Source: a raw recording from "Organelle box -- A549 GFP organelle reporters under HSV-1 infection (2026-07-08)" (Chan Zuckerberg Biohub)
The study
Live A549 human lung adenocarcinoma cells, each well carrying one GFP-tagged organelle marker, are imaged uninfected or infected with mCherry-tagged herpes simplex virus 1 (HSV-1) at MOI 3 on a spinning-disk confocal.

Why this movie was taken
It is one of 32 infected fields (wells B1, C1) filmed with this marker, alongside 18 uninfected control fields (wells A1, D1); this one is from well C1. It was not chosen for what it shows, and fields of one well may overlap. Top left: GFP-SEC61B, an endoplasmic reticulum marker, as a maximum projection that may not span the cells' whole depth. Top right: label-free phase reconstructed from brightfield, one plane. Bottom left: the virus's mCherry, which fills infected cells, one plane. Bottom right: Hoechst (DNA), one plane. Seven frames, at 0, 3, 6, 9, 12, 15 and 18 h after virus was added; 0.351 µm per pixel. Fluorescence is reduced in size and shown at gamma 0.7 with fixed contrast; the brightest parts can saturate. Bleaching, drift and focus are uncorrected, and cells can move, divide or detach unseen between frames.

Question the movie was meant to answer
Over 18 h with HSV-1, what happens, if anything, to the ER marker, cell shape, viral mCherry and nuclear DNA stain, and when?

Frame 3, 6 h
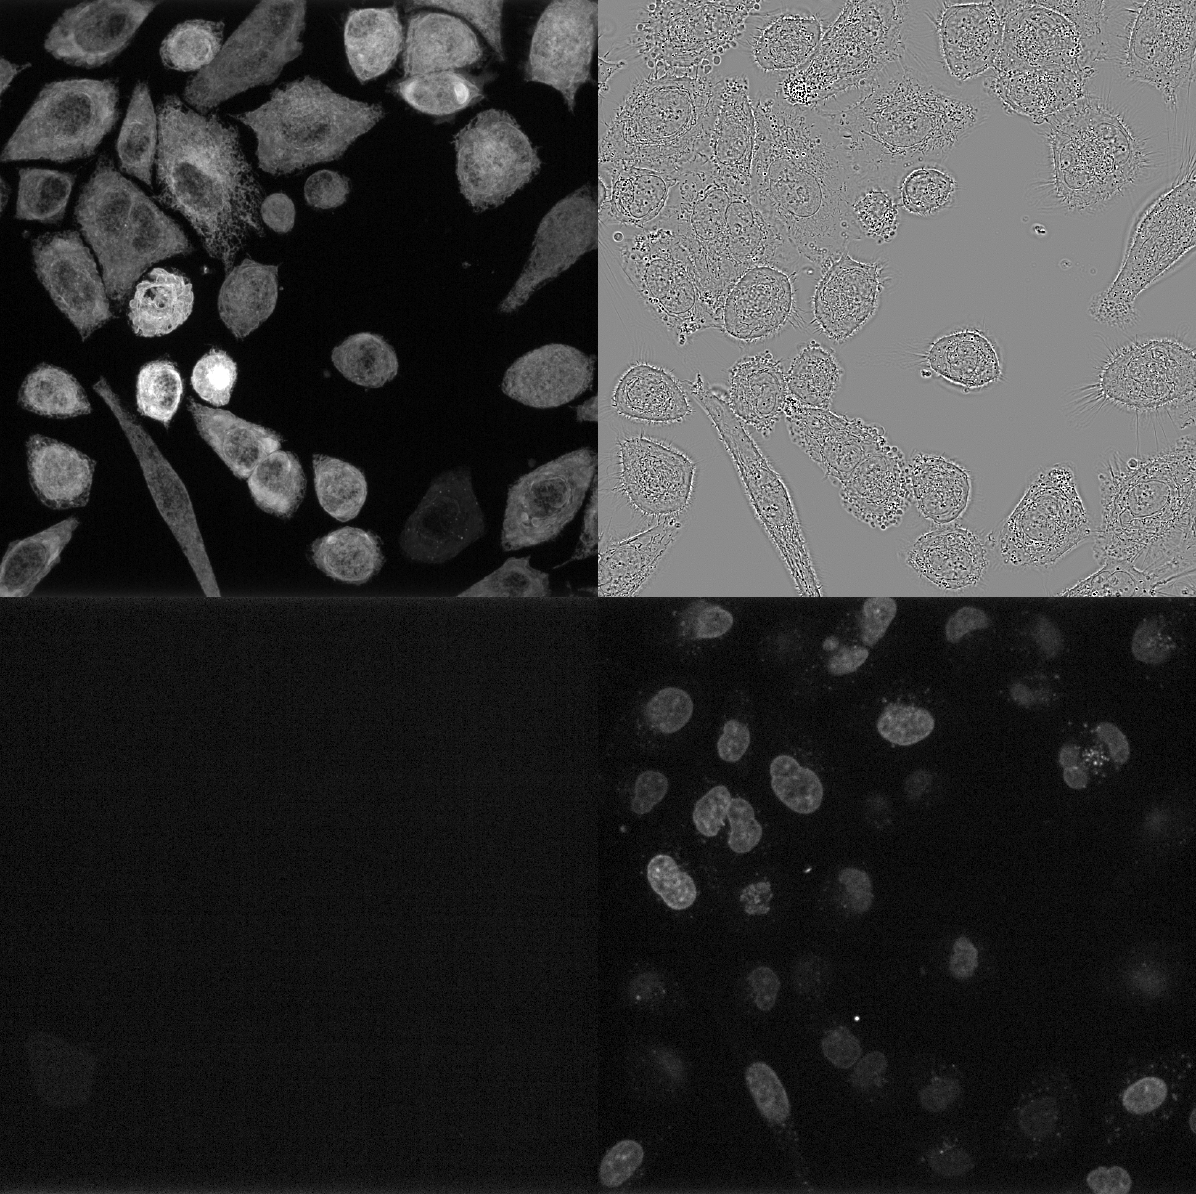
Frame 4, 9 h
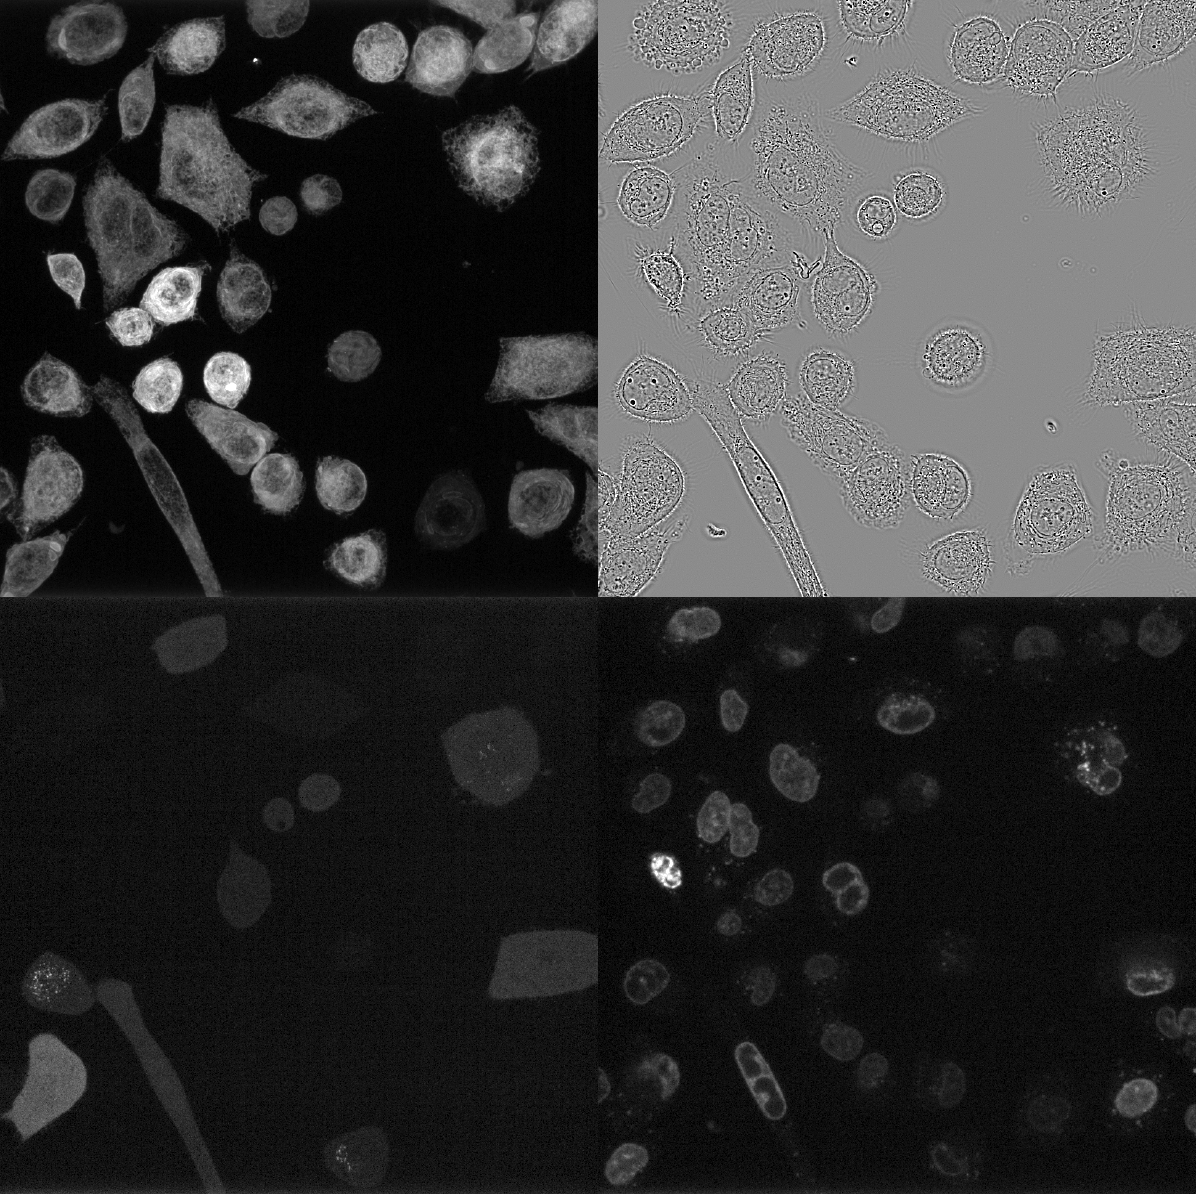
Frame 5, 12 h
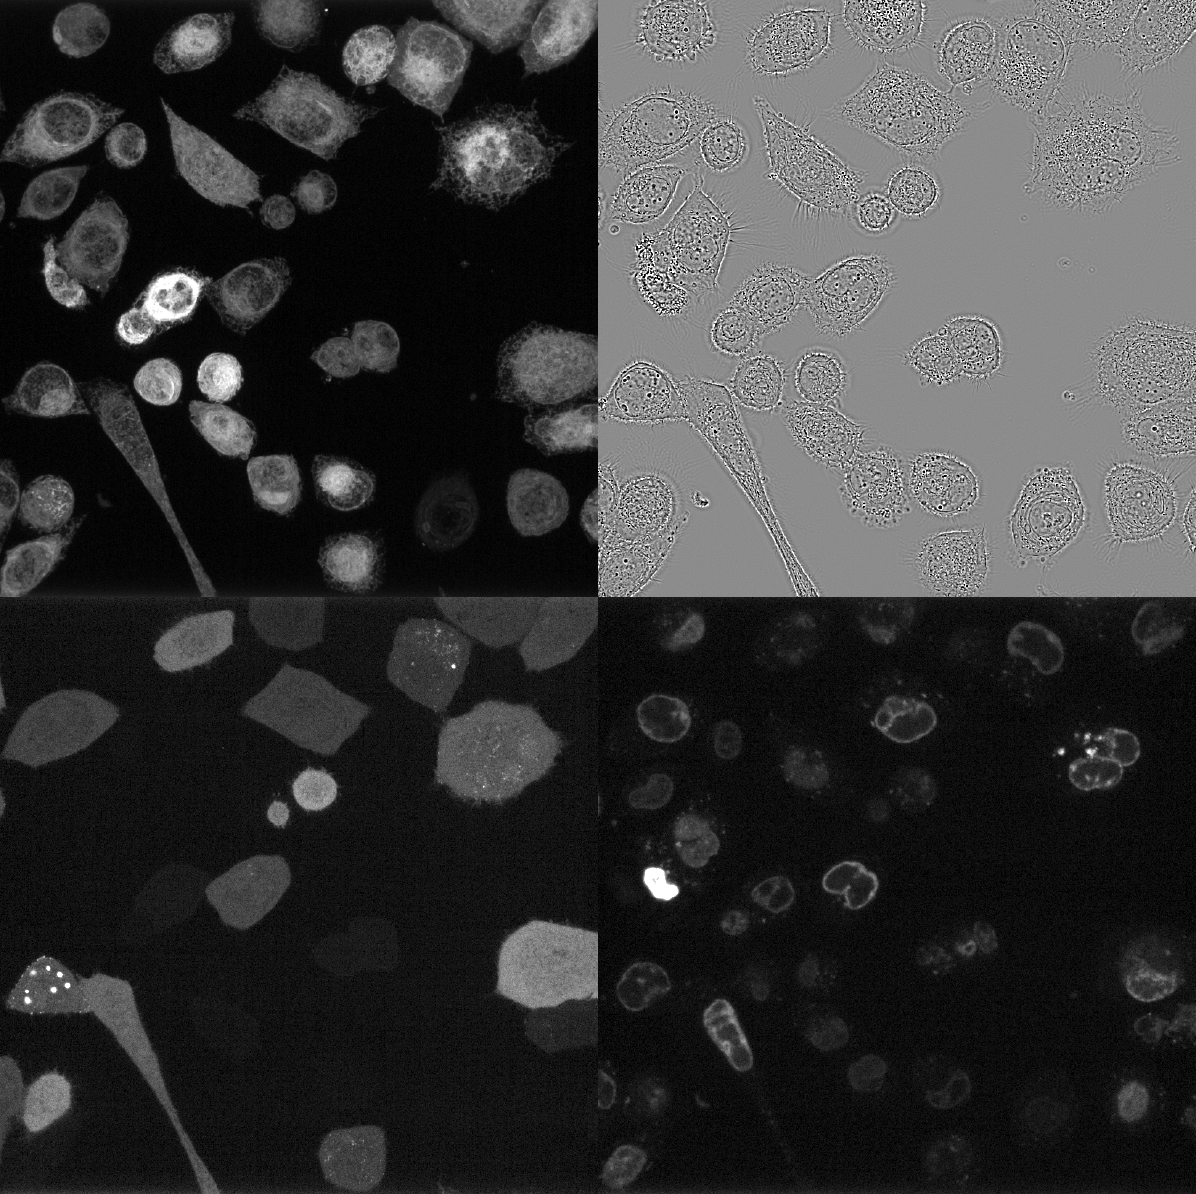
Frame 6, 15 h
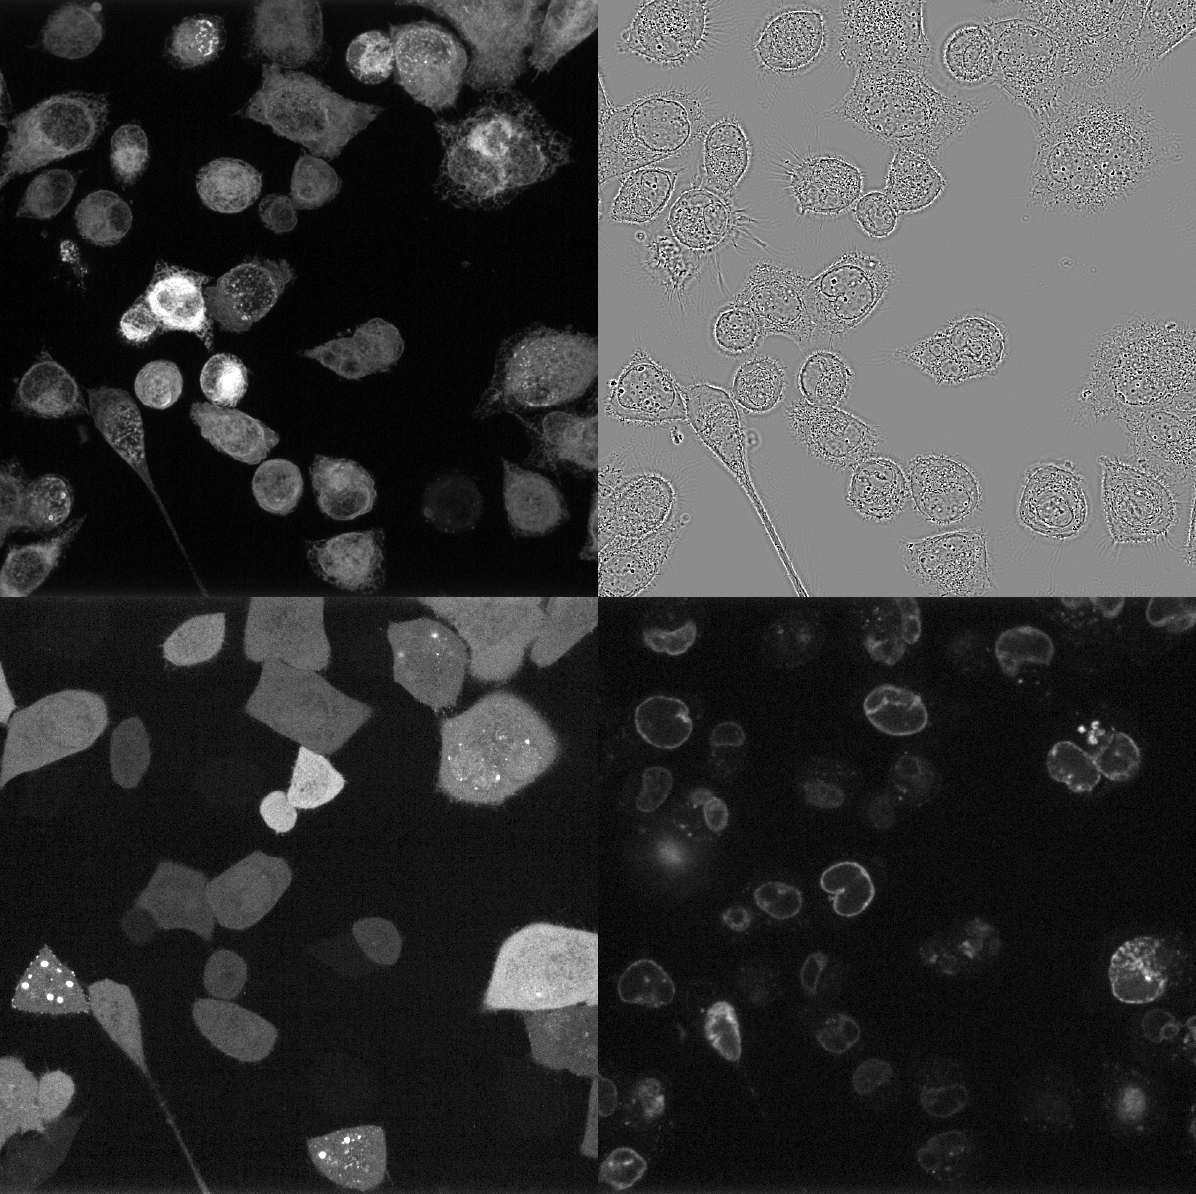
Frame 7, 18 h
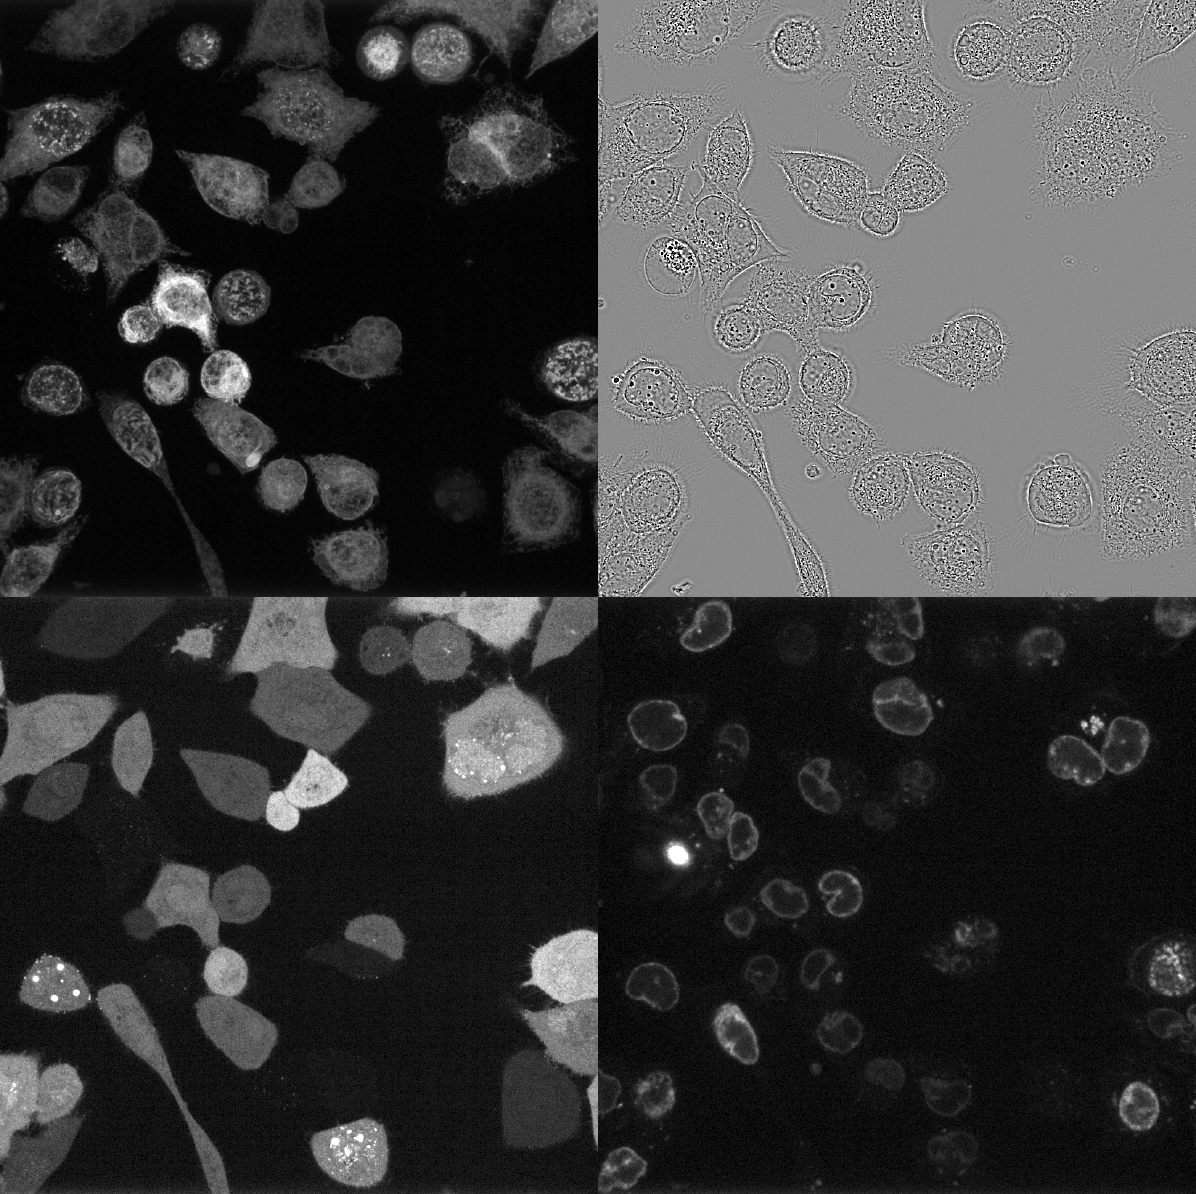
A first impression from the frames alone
Infected cells gather ER marker into foci and patches over hollowed nuclei, hours after reporter onset. Seen: GFP-SEC61B stays continuous at reporter onset. It becomes flecks at 12 h in the first mCherry-positive cell, foci at 15 h in the C-shaped-nucleus cell, and coarse patches at 18 h in both round and spread positive cells. In the tracked early expressors the foci trail visible mCherry by about 6-9 h. The notes report the same foci in other infected fields and none in uninfected interphase cells. Known: late HSV-1 infection loads the ER with glycoproteins and remodels the nuclear envelope for capsid egress. Inference: the foci could be envelope infoldings or expansions, stacked smooth ER, ER-phagy, or aggregation of the tagged protein. The maximum projection cannot separate these.

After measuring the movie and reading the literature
Herpes: nuclear-area ER signal breaks into spots
In about a third of the strongly virus-positive nuclei counted late in infection (23 of 64, in four films), the endoplasmic-reticulum signal over the nucleus had become spotty or patchy, against 1 of 90 uninfected nuclei; in seven cells followed by eye this came about 3 to 6 hours after the viral red protein became visible.

Tests that the mechanism needs could not be run: no z-stacks, second ER marker, lamin stain, EM, inhibitor or mutant. Cause and exact position are therefore untested, and rounding was not scored cell by cell.

What is seen: at 15-18 h, 23 of 64 strongly mCherry-positive nuclei in four infected fields carry GFP-SEC61B foci above the control 99th percentile, against 1 of 90 uninfected nuclei in two fields. Counts are per frame, so cells repeat, and fields in a well may overlap. The phenomenon is in all four infected fields opened, from both infected wells, and by eye in neither control field.

In seven cells picked because they form foci, the ER is smooth when mCherry first shows, and foci follow about 3-6 h later. Nine hours applies only to patches. At onset nuclear focus density rose in six of seven, and exceeded cytoplasmic density in six of seven. The left spread cell is clearest: nuclear density 46 to 112, cytoplasm 45 to 30, between 15 and 18 h.

Several measurements go against a tidy story. Forty-one of 64 strongly positive nuclei are below threshold. Low-mCherry nuclei (4/42) score no higher than negative ones in the same wells (6/45, five of them in the main movie). A very bright giant cell has no foci. Rim fragmentation is striking in two of three cells but fails as a population test: 6/64 strongly positive against 4/45 negative nuclei. Nuclear-area GFP rose in two of three cells, with unchanged surrounding ER in only one. The right-edge cell had equal nuclear and cytoplasmic density at onset.

Could the projection have produced it? It does not plausibly create foci, since neighbours and controls under the same projection stay smooth. It could exaggerate them: as a cell or nucleus thickens, ER at several heights is summed into one view, and changed depth coverage could alter contrast. It also makes envelope, intranuclear and overlying ER indistinguishable. The nuclear outline comes from a single plane. Display gamma was inverted before measuring; saturation was slight.

Best guess, about 50%: late remodelling of the nuclear envelope or ER on it. Tag clustering and general cytopathic ER breakdown are serious rivals. No paper accompanies the data. The nearest opened paper, PMC6107581, shows ESCRT and egress-complex puncta at the nuclear rim in HSV-1 without calnexin; PMC6406291 finds calnexin's envelope ratio unchanged. What is left as new is the SEC61B foci themselves and their delay after the reporter, in the cells counted here.

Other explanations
1. Clustering or aggregation of the tagged SEC61B without membrane growth, about 20%. For: one tagged marker, coarse patches. Against: very bright GFP cells in the main movie stay reticular. Decisive test (untagged ER protein) cannot be run.
2. General late cytopathic ER breakdown, dying or rounding cells, about 17%. For: some focus-bearing cells round up by 18 h, a shrinking remnant is granular, the right-edge cell is also patchy outside the nuclear mask, and mCherry-negative late nuclei in infected wells also score (6/45). Against: foci first appear in cells still spread (left cell; C_1_14, B_1_14), and infected-well nuclei at 6 h, when many cells look rounded by eye, are almost all smooth (1/92). Roundness itself was not measured, and rounded uninfected cells were too few to compare.
3. ER-phagy or nuclear-envelope-derived autophagy, about 6%. Nothing here tests it; enrichment over nuclei argues weakly against ordinary cytoplasmic ER-phagy.
4. Projection effect, about 5%: see full report.
5. mCherry bleed-through, saturation or focus, about 2%: bright mCherry cells without foci and smooth neighbours in the same frame argue against it.

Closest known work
NEAREST OPENED: PMC6107581. HSV-1 recruits CHMP4B-EGFP to nuclear-rim puncta with lamin A/C and the nuclear egress complex; depleting CHMP4 gives aberrant rim and intranuclear puncta with inner-membrane invaginations. Same: punctate nuclear-rim change in HSV-1 infection. Differs: ESCRT, viral and lamin puncta, not associated with the ER protein calnexin; HeLa. LEFT AS NEW: a general ER membrane marker, SEC61B, becoming focal over nuclei, with live timing against the viral reporter.
PMC6406291 (opened): VAPB NE:ER ratio 1.18 to 1.80 by 16 h, calnexin ratio unchanged. Same: ER-family protein gathers at the envelope. Differs: ratio, no ER foci in passages read.
PMC6681629 (opened): nuclear membrane folds and invaginations by EM with Us3-deleted HSV-1. Differs: mutant, EM.
PMC8412291 (opened): HSV-2 egress complex makes invaginations or extravagations. Differs: mostly transfection, viral proteins labelled.
PMC9366835 (opened): uses Sec61-beta plasmids, mainly HCMV; no such HSV-1 foci in passages read.
PMC5797141 (opened): torsinA and HSV; no ER-marker foci in passages read.
PMC6080407 (opened): search words including Sec61 not matched.
Search only, not opened: PMC8673650, PMC7140721, PMC6584977. Only passages were read, and only openly licensed papers were searchable.

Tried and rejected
Peak counting and a first per-nucleus threshold separated groups poorly: ordinary ER mesh gives peaks, and one frame mis-segmented because of a hot Hoechst object. Replaced by cell ROIs and a clipped, solidity-filtered nuclear mask, which excludes lobed nuclei such as the C-shaped one. Rim fragmentation as a population marker was rejected: 6/64 high vs 4/45 negative. A general rise of nuclear-area GFP was rejected: 2 of 3 cells, and surrounding ER unchanged in only 1. Dose dependence on mCherry was rejected (high 23/64, low 4/42, negative 6/45). Peak depth within the mask cannot give height. GFP-Hoechst correlation had no consistent sign once foci formed. Literature searches found no report of the same ER-marker foci.

